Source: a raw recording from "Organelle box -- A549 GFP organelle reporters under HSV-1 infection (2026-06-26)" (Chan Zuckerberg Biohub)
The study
Live A549 human lung adenocarcinoma cells, each well carrying one GFP-tagged organelle marker, are left uninfected or given mCherry-tagged herpes simplex virus 1 (HSV-1) at MOI 3 and imaged on a spinning-disk confocal every 3 h.

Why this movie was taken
It is one of many fields in a collection that pairs organelle reporters with infection; nobody chose it for what it shows, and it may be uneventful. This well received virus. Four panels show one field. Top left: GFP-tagged CLTA, a marker for clathrin-coated vesicles (maximum projection that may not span the cells' whole depth). Top right: label-free phase reconstructed from brightfield, one plane. Bottom left: the virus's mCherry, which reports infected cells, one plane. Bottom right: Hoechst (DNA), one plane. There are 7 frames, at 0, 3, 6, 9, 12, 15 and 18 h after virus was added; 0.352 µm per pixel. Contrast is fixed, fluorescence is shown with gamma 0.7, and the brightest parts can saturate. Bleaching, drift and focus are uncorrected. Cells can move, divide or detach unseen between frames. Uninfected fields (well A6) were filmed the same way.

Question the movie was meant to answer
Do the clathrin reporter, cell shape, nuclei and viral mCherry signal change over 18 h after virus is added, and if so, how and when?

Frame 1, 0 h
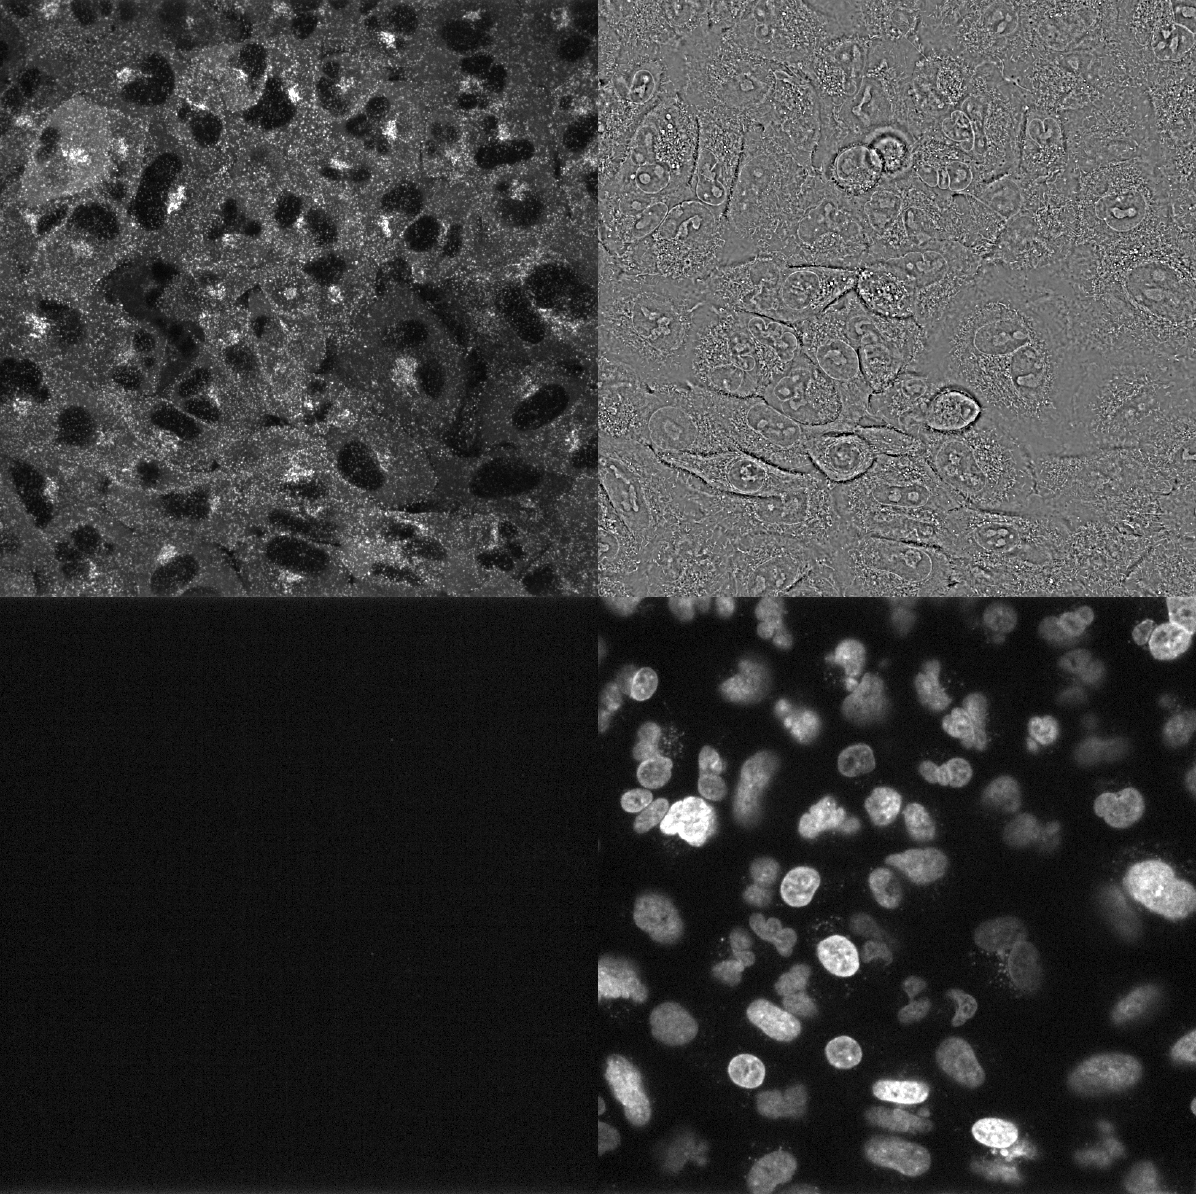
These A549 lung epithelial cells carry clathrin light chain A, part of the coat that bends membrane into transport vesicles. Clathrin normally cycles between a soluble cytosolic pool and coats at the plasma membrane, where it drives endocytosis, and at the trans-Golgi network and endosomes, where it sorts cargo. All of these pools appear to be present here: CLTA-GFP gives a diffuse haze excluded from nuclei, fine puncta scattered through each cell, and a bright cluster beside many nuclei, probably Golgi and endosomal coats. Reporter level differs between cells, so later changes are best judged within cells.

HSV-1 delivers its genome to the nucleus, replicates there, and in other work takes its final envelope from trans-Golgi or endosomal membranes. The experiment therefore tests whether infection disturbs this clathrin system along with the nucleus and cell shape.

At 0 h viral mCherry is essentially at background, as expected before new viral protein is made; it cannot show whether particles have bound or entered. The monolayer is nearly confluent, with mostly flat cells, clear nucleoli and only a few rounded cells, perhaps dividing or loosely attached. Many nuclei are already lobed or clustered and vary in Hoechst brightness, so irregular nuclei alone cannot later be read as viral damage.

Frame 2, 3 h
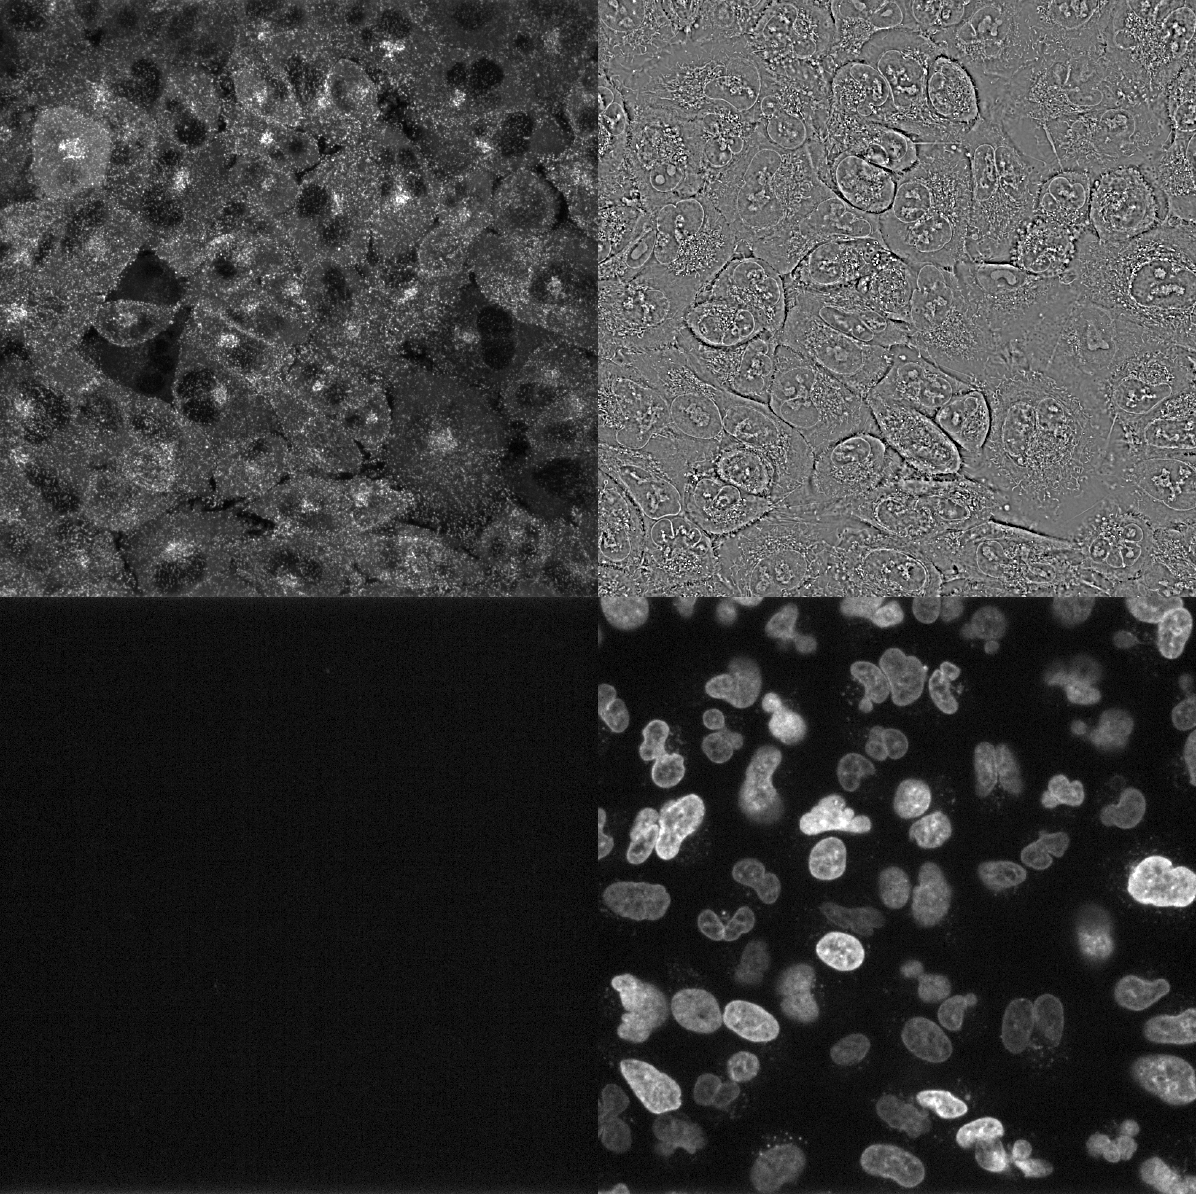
The cells are probably in the hidden early phase of infection, with no visible viral output yet: mCherry is still at background in every cell. In other work HSV-1 genomes reach nuclei and immediate-early genes switch on within a few hours, but the tagged protein must accumulate and mCherry must mature before it glows, so this darkness does not show that cells escaped infection.

The clathrin system keeps its organisation. CLTA still forms scattered puncta and a juxtanuclear cluster in most cells, so Golgi and endosomal coats have not visibly dispersed. Puncta and haze now overlie many nuclei, more likely because a different depth is sampled or cells have thickened than because clathrin entered them; Hoechst nuclei also look crisper.

The monolayer is rearranging. The rounded pair seen at 0 h appears to have flattened, perhaps daughters respreading after division, while other cells pack into groups with sharper, taller borders. Uninfected fields at 3 h instead stay flat and spread into their gaps, so this early drawing-in may already be a response to virus, although those fields started sparser and medium change or crowding could contribute. Nuclei remain lobed, with nucleoli intact.

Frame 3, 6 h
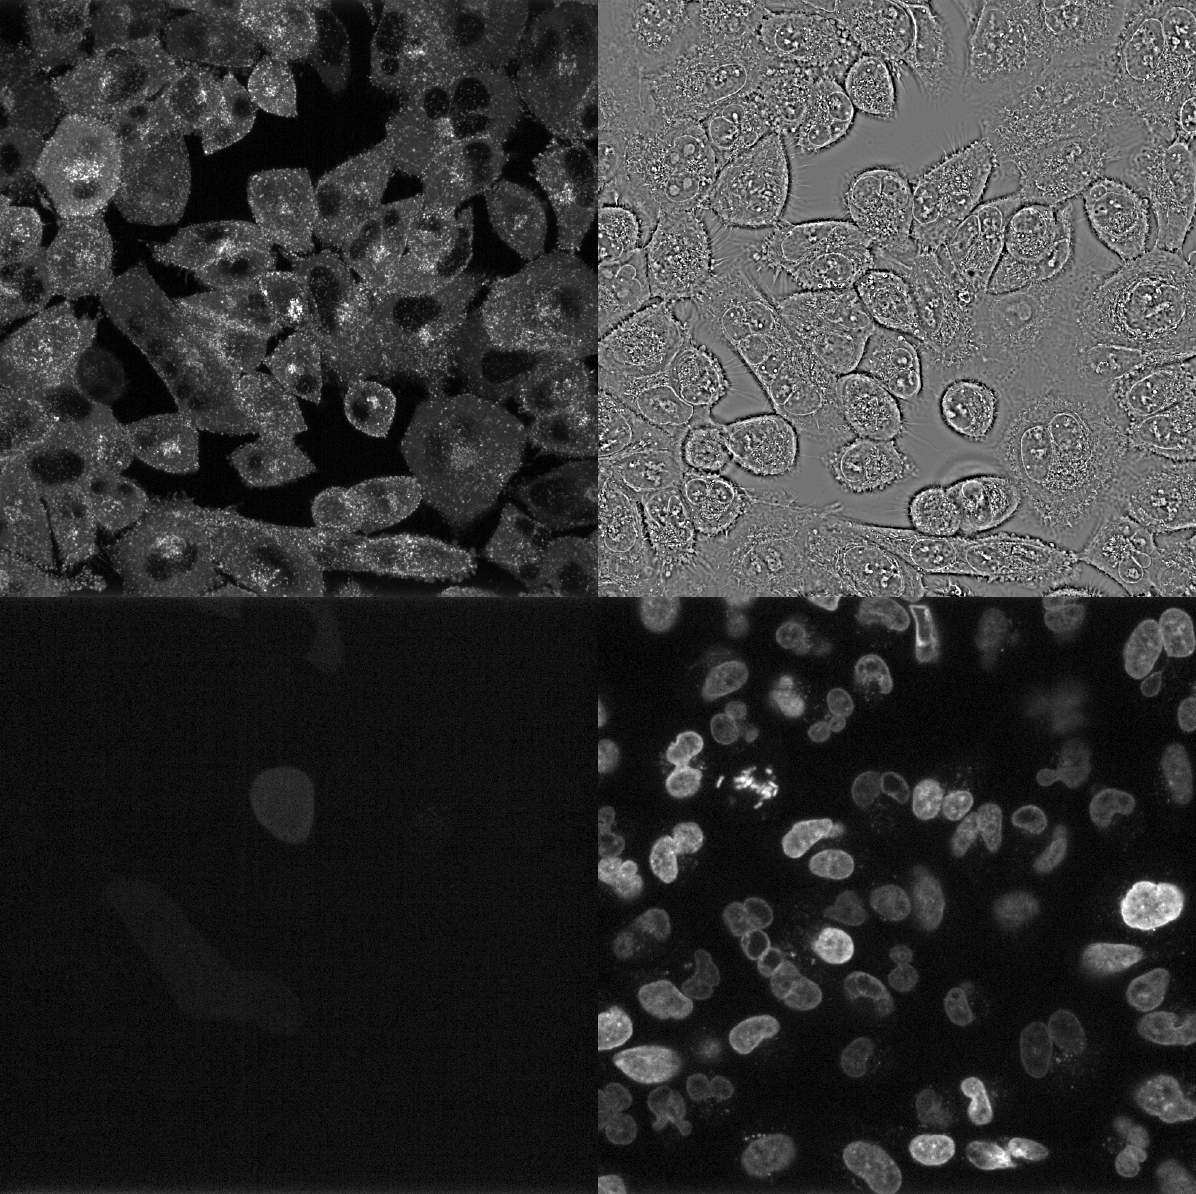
Infection has become visible, and the viral program is moving from hidden to productive. A few cells now hold weak mCherry throughout the cell: a compact one, a long multinucleate one, one near the field's upper edge and a very faint one. Each has a nucleus or nuclear lobe with Hoechst pushed into a thin rim around a dark interior, unlike at 3 h. In HSV-1, expanding replication compartments push host chromatin outward (PMC6832731), the probable cause here. Similar hollowing in cells without clear mCherry may mean the reporter lags.

The monolayer has also begun to pull apart: cells contract and round, leaving gaps and fine retraction fibres, and the covered area falls from nearly all of the field to about 86%. Uninfected fields keep closing their gaps over the same hours, so early infection is the likeliest cause, even though most retracting cells still lack mCherry. Something else carried in the virus inoculum is not excluded.

CLTA puncta and many juxtanuclear clusters persist. The compact mCherry cell keeps bright puncta and the long one holds finer, dimmer ones, so no consistent clathrin response is evident. One mCherry-dark cell has condensed, scattered chromosomes, probably a disordered mitosis.

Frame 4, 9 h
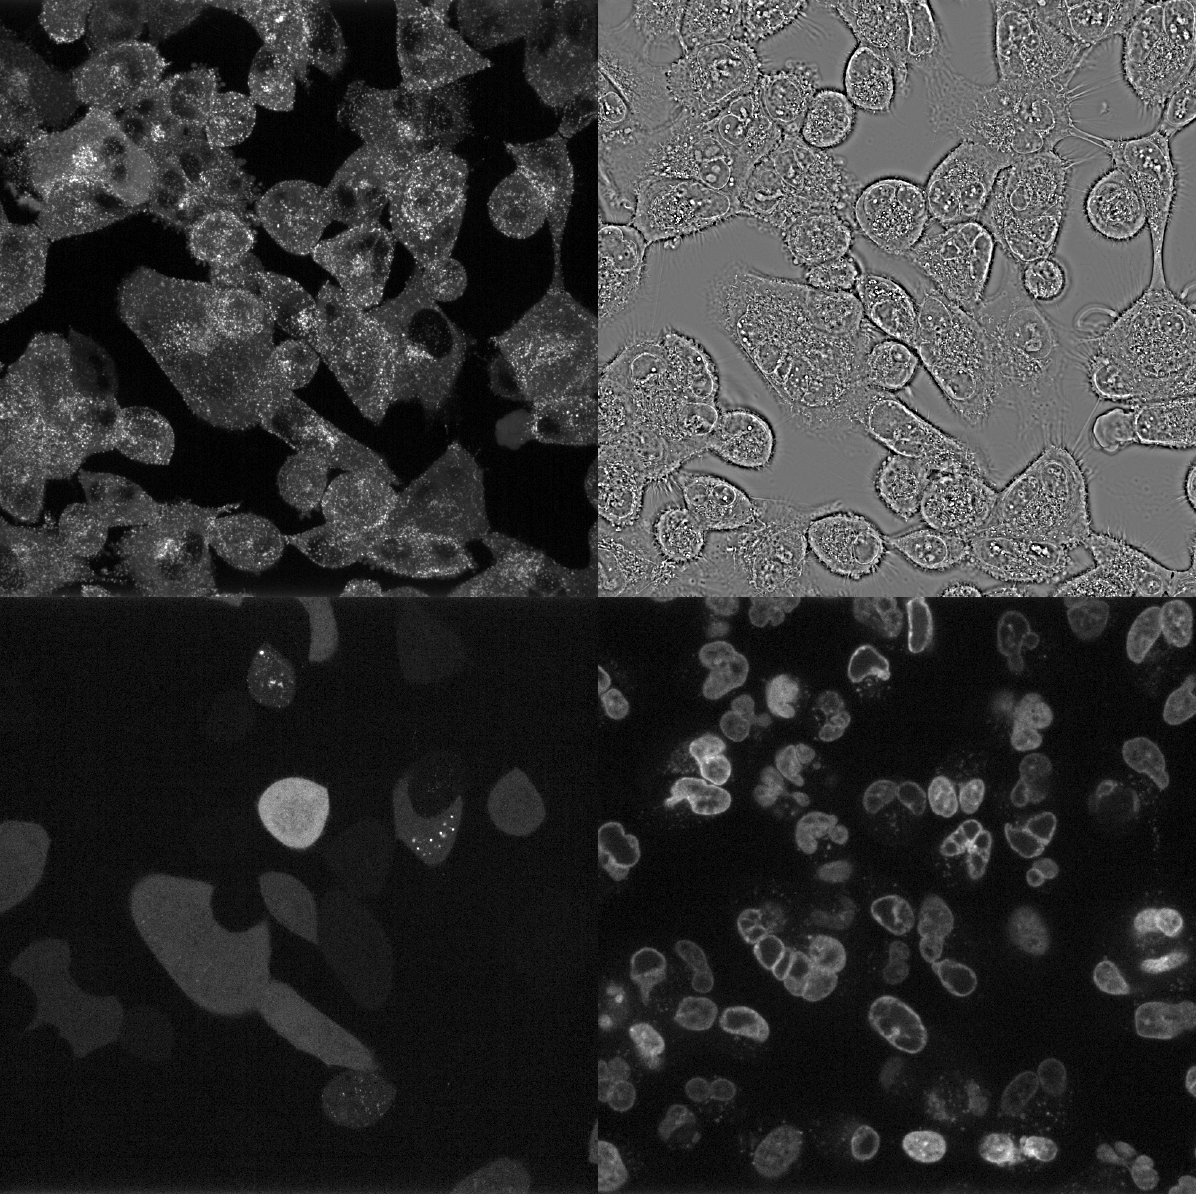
Viral gene expression accelerates and spreads between 6 and 9 h: about twenty cells now hold mCherry, several only faintly, up from a few. The compact cell that led at 6 h is still far brightest, so infections are probably progressing asynchronously from the original inoculum; onset can vary between cells by more than 3 h even at high dose (PMC5671993), and a second round seems early. A few cells also contain mCherry puncta, possibly aggregates or material in endosomes or lysosomes.

The long multinucleate mCherry cell has broadened and probably merged with a dark neighbour. At 6 h that neighbour lay along its flank with its own outline and a bright, filled nucleus; now mCherry fills both territories and a still-filled nucleus sits beside the hollowed chain. Viral glycoprotein-driven fusion would explain this, though spreading over a neighbour could look alike.

Hoechst is hollowed into rims in many nuclei, a change absent from uninfected fields, which supports expanding replication compartments. Cells continue to contract and round, leaving about a quarter of the field bare, as cytoskeleton and adhesions probably fail. A flat, nearly mCherry-dark cell still has a filled nucleus, but some other dark cells round too.

CLTA puncta persist everywhere. Compact juxtanuclear clusters look fewer and puncta more scattered, including in the brightest cell, though rounding alone could redistribute them, and two mCherry-positive cells keep tight clusters.

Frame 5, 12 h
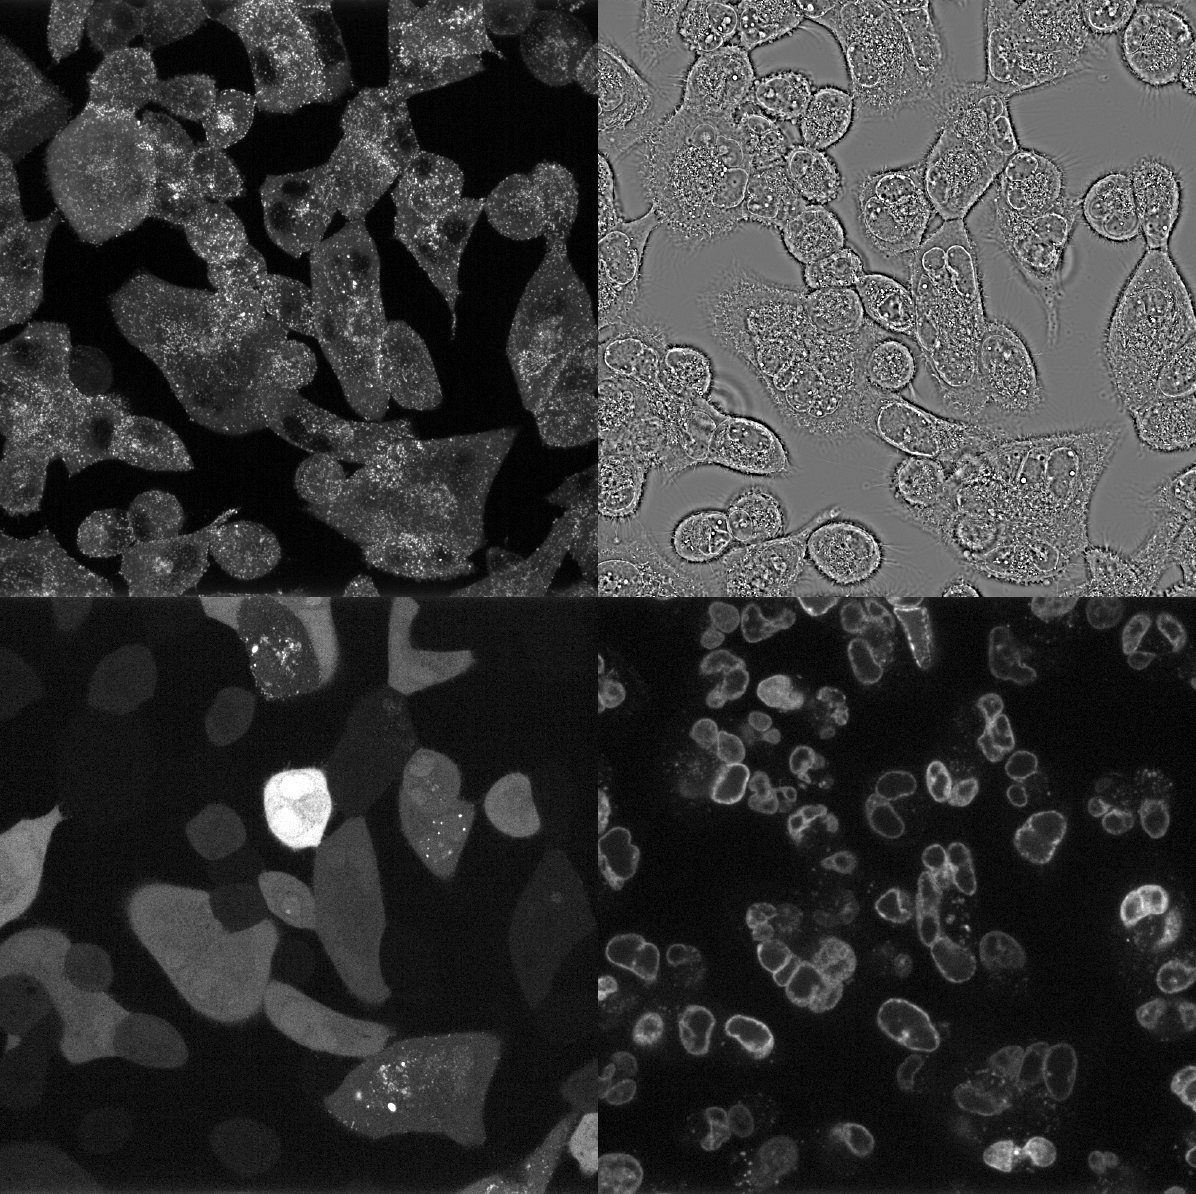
Cells are now merging while viral gene expression becomes widespread. Two faintly mCherry-positive cells that touched but were separate at 9 h, one with a clover-shaped group of nuclear lobes, now form one long cell: a single outline and even mCherry enclose the nuclei of both. The punctate, rounded cell next to a flat dark neighbour at 9 h likewise appears to share one broad, multinucleate outline with mCherry throughout. Viral glycoprotein-driven fusion is the likely cause, though respreading or overlap could mimic the second case.

The mCherry-positive share of the cell area rises from about a fifth to nearly three-fifths, and the compact leading cell has brightened to saturation. In that cell and in a neighbouring pair, mCherry is enriched over the hollowed nuclei, so the tagged product probably enters the nucleus. Hoechst rims now mark most nuclei, including many in dim cells, which strengthens the case that reporter lags nuclear remodelling. A contracted mCherry-dark cell still has a filled nucleus.

Retraction has nearly stopped: the cells still cover about 70% of the field, and many remain spread.

CLTA puncta persist, but most mCherry-positive cells have scattered puncta; the clearest compact juxtanuclear clusters sit in dim or dark cells. This suggests Golgi or endosomal dispersal, as reported for Golgi proteins in other HSV-1-infected cells (PMC5572415), though shape and depth still confound it.

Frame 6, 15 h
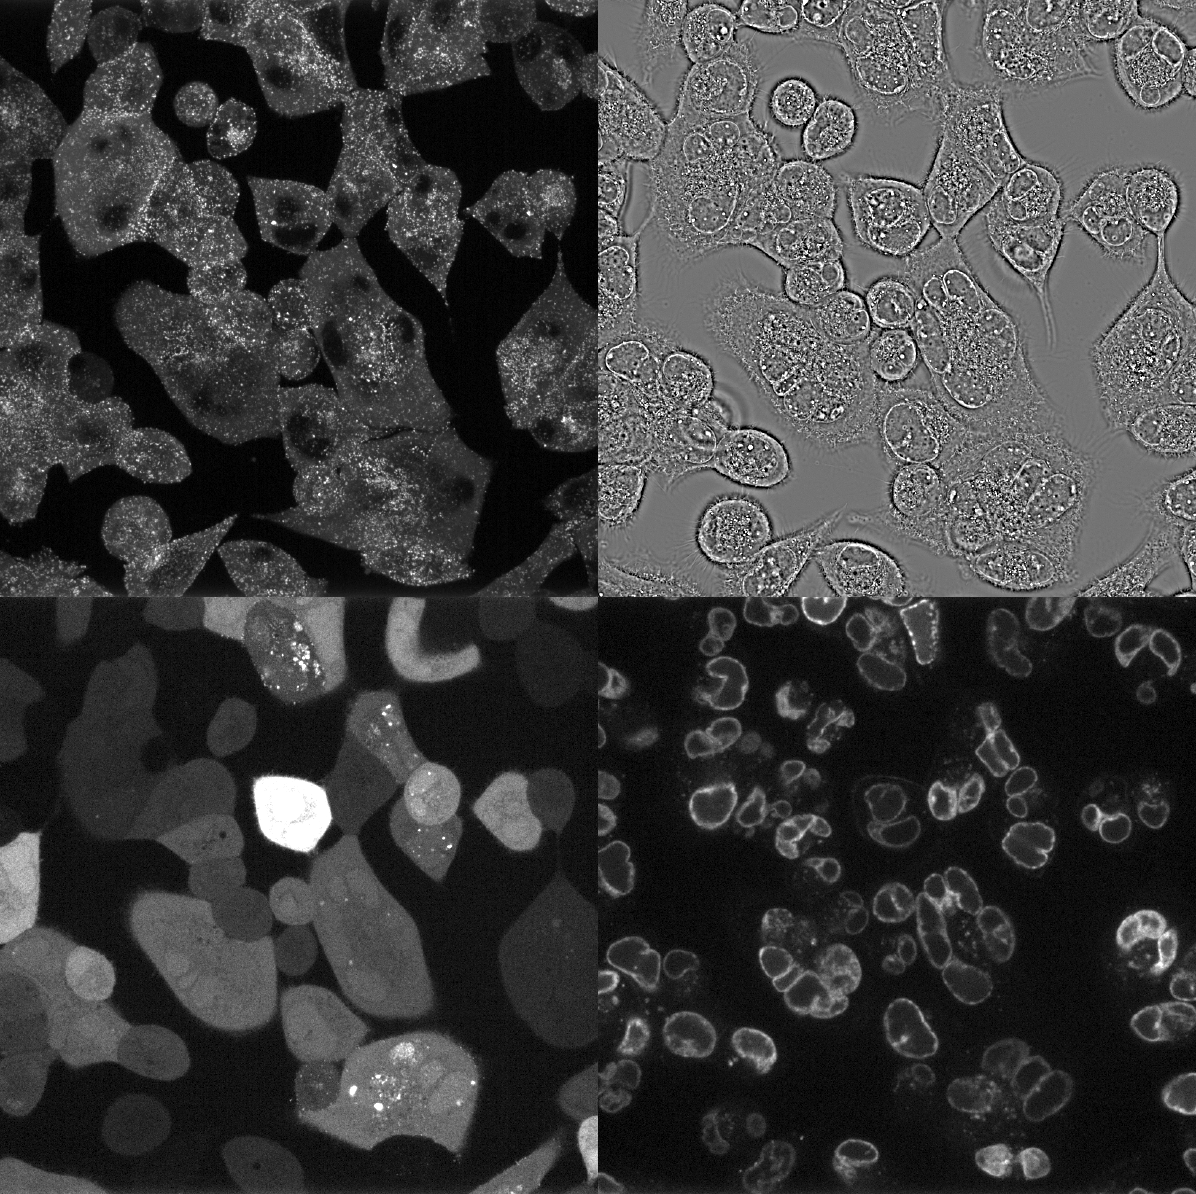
Infected cells continue to merge as well as to make more viral protein. At 12 h the long multinucleate cell lay against a separate, mCherry-dark neighbour. Now one broad outline holds mCherry throughout and takes in that neighbour's hollowed nucleus. Fusion driven by viral glycoproteins at the cell surface is the best explanation, and it strengthens the earlier candidates, though overlap remains possible. Even mCherry alone is not proof: a large cell and the rounder one against it now match in mCherry, yet a sharp CLTA-marked boundary still separates them.

Nearly every cell now has at least weak mCherry, including the large cell that was almost dark at 12 h. The signal is enriched over nuclei in several multinucleate cells, and bright mCherry puncta have enlarged or newly appeared in a few. Hoechst rims persist and become only slightly more common. The saturated leader is still attached and intact, so there is no sign of lysis.

CLTA puncta persist. In both the newly broadened cell and the broad multinucleate cell below it, they concentrate among the nuclei, so clathrin-bearing organelles may scatter when infection disturbs the Golgi, then regroup in merged cells.

